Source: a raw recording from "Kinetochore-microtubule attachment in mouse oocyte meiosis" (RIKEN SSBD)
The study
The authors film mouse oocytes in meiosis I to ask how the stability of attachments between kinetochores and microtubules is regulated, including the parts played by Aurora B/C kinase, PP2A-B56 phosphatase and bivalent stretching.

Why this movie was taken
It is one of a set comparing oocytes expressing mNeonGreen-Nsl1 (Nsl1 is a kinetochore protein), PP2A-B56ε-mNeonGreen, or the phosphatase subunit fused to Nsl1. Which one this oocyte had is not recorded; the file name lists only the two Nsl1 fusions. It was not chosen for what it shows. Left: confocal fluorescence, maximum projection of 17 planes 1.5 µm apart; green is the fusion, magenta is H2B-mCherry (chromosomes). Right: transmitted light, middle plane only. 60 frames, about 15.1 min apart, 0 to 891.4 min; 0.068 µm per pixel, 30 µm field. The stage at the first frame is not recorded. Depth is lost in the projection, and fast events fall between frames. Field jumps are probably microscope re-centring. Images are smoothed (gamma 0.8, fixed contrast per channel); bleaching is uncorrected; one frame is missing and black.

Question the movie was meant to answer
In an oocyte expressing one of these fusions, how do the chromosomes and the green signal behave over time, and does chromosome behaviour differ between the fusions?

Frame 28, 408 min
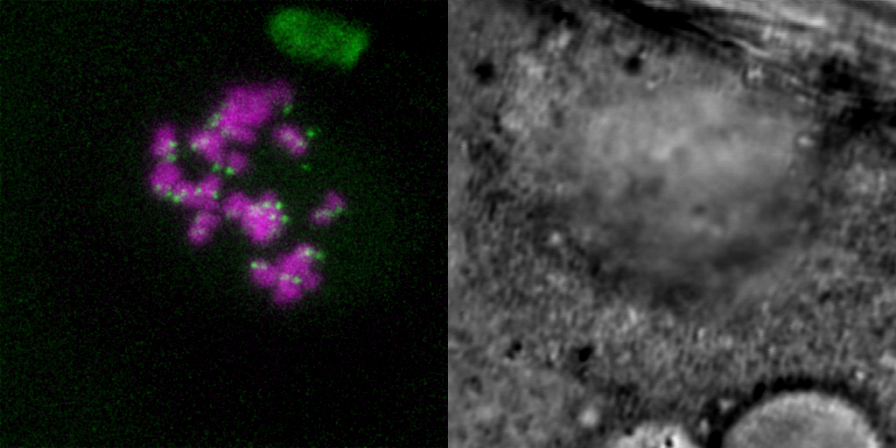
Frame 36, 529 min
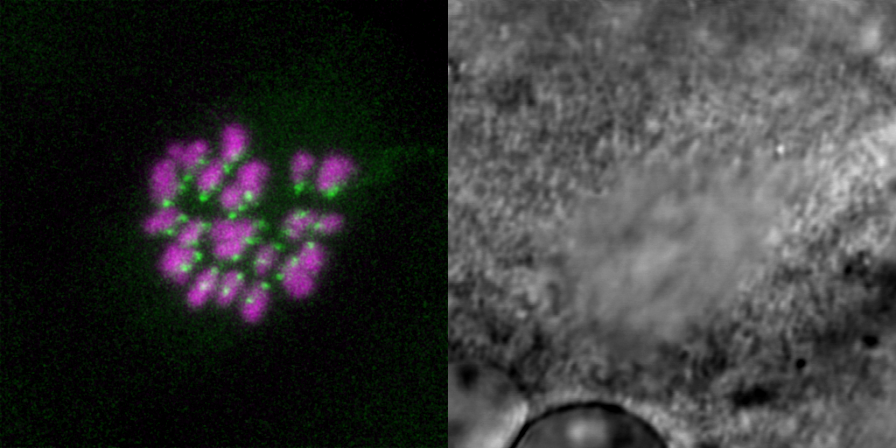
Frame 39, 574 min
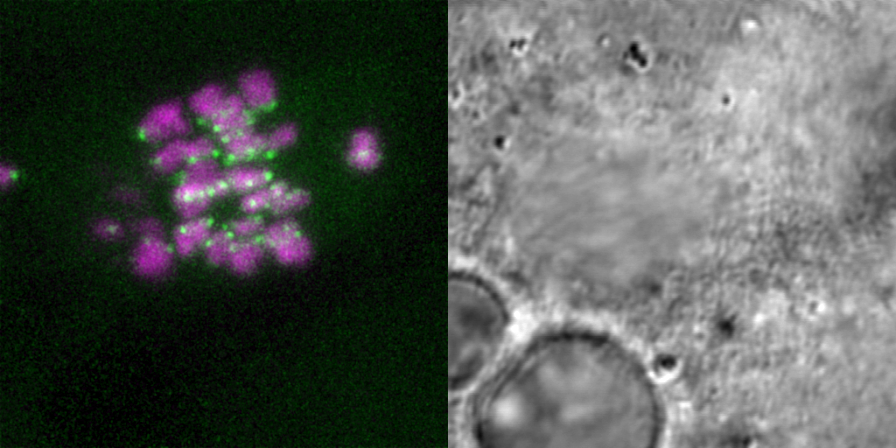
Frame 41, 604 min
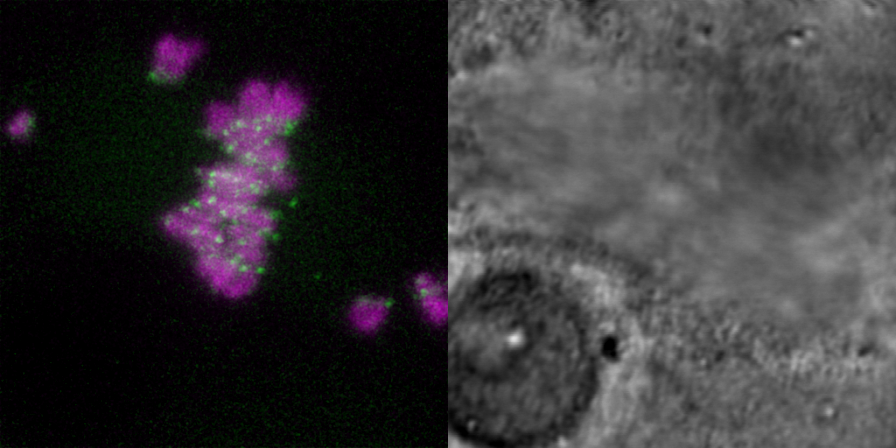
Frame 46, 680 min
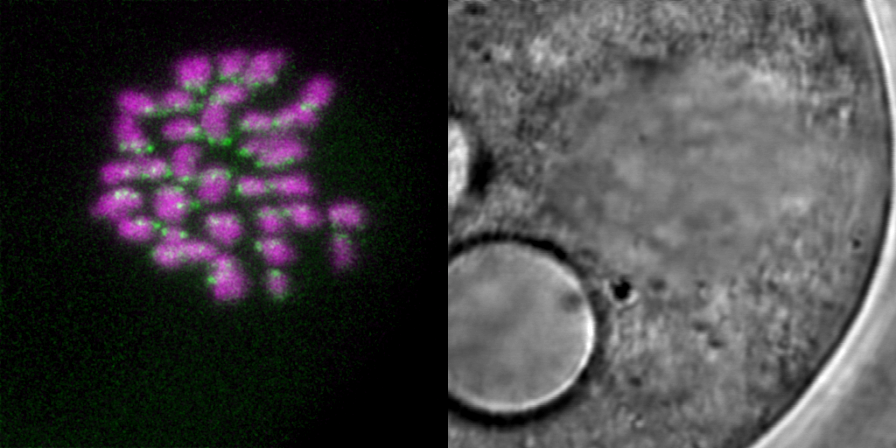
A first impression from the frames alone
Both anaphase I groups appear to end up on one meiosis II spindle. Seen: the retained set is about 20 well-spread bodies at 529 min. Dim chromosomes appear beside it at 499 and 514 min, and several more at 559-574 min. A late group of about five comes in from 619-650 min. By 680 min there are more than 30 bodies, and the notes measured roughly doubled total H2B-mCherry. Known: a mouse oocyte should discard half its chromosomes in the polar body. Inference: the polar body failed to seal or was taken back, and the two groups then shared one spindle. If so, the movie catches a live route to a diploid-like meiosis II oocyte, with arrivals spread over about 2-3 h rather than one fusion step. Premature sister separation would raise the count but not the total chromatin.

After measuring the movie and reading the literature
Discarded chromosomes seem to rejoin the egg's set
In one of four mouse egg cells filmed, chromosomes arrived beside the retained set after the first division and its chromosome content about doubled, as if the half meant to be discarded had come back.

In 1 of 4 oocytes, the halving of chromosomes at the first meiotic division appears to be undone. What would prove it cannot be tested here: no membrane or tubulin label, no 3D stacks, no view of the whole oocyte.

A mouse oocyte should discard half its chromosomes in the first polar body and keep about 20 dyads (joined sister pairs). Here anaphase I is seen in frames 19-20, and the retained set is spread out in frames 28-36. Extra bodies then appear beside it: dim in frames 34-38, sharper in frames 38-44. From frame 46 there is one large set.

Summed H2B rises 2.26-fold between the spread states of frames 28-36 and 46-49. The ratio stays between 1.96 and 2.37 at three thresholds and with either starting window, and the total returns to about this oocyte's meiosis I amount. L22 and L27 rise about 1.5-fold and L8 does not rise. Isolated arriving bodies are often dyad-sized, which, with the doubled total, argues against separated sisters.

Some measurements do not help. Green foci double here, but rise by a similar factor in unmerged L22. Blob counts rise from 23-29 to 40-46, but the detector over-counts. Chromatin seen separately outside the plate never exceeds 1870 units, against a rise of about 7800, so most of the return was not individually watched. Arrivals over 2-3 h are seen, but they do not exclude fusion of two spindles.

Could projection have produced it? It certainly distorts the timing, since an edge-on plate hides signal and the plate turns face-on by frame 46. It is unlikely to produce a doubling between two spread states, but a polar body lying exactly over the plate would, and only the 3D stacks can exclude that. In L22 a nearby partner set stays distinct.

Regression of a polar body is about an even bet. A midbody-like disc dims after frame 28 and a dome-like boundary is lost, but the disc reaches the field edge and L27 loses its own without merging.

The outcome is known: after Spire1/2 depletion, oocytes that fail cytokinesis form two spindles that fuse, giving a diploid egg (PMC3128265). The readable source abstract does not mention it. The cause is untested; injection and 15 h of imaging are possible. The construct is unrecorded, so nothing can be said about which fusion, if either, matters.

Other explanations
1. Intact polar body above or below the plate, projected onto it. For: projection loses depth; in L22 a separate partner set lies close by; most of the added chromatin was not watched arriving. Against: even disc with similar brightness throughout in frames 46-48; no polar body outline in the mid-plane. About 8%. The 3D stacks would settle it.
2. Projection, focus or H2B expression effect. For: L22 and L27 also rise about 1.5-fold; the edge-on plate in frames 40-42 hides signal. Against: ratio 1.96-2.37 between spread states at every threshold. About 5% as the whole cause; it certainly distorts timing.
3. Premature sister separation. For: raises the body count. Against: cannot double chromatin; several arrivals are dyad-sized; body area does not halve. About 2%.
4. Only part of the partner set returned. For: only about 4-6 bodies seen at once. Against: total returns to the meiosis I amount. About 3%, because expression drift (1.5-fold in two others) could mimic some of the rise.
5. Fusion of two complete meiosis II spindles, against piecemeal joining. Both are versions of the main explanation; not separable without tubulin.

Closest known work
PMC3128265 (opened by passages): nearest. Same: in mouse oocytes depleted of Spire1/2, anaphase I without cytokinesis is followed by two spindles that fuse into a joined metaphase II spindle, giving a diploid egg (live imaging, H2B and tubulin). It also reports cytokinetic failure without Fmn2. Differs: there 68% of depleted oocytes failed to assemble a furrow; here there was no such depletion, a midbody-like disc was seen first, and tubulin was not imaged. Left as new: at most the possible midbody stage and piecemeal joining, both unproven.
PMC6168559 (opened by passages): polar protrusions recede when the spindle collapses before extrusion is complete, after drug-induced Cdk1 inactivation. The passages read do not show a shared meiosis II plate.
PMC10654508 (opened by passages): meiotic midbody ring and cap; oocytes with a laser-damaged cap still extruded polar bodies.
PMC10979585 (opened by passages): KIFC3 loss disrupts midbody and extrusion; no merger in passages read.
PMC3878103 (opened by passages): MKlp2 inhibition blocks extrusion; no merger in passages read.
PMC4074394 (searched inside, no matching passages).
PMC2082075 (opened by passages): not relevant.

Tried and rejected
Green focus counts as proof of doubling: rejected, because they also rise in unmerged L22. Watershed counts: unstable. Fading midbody as proof of regression: rejected, because L27 loses its green body without merging and the disc in main leaves through the field edge. Exact timing from intensity: rejected, because of plate tilt. Summing watched arrivals to account for the whole increase: failed, at most 1870 units seen outside at once against a rise of about 7800. Merger in L22: not found.

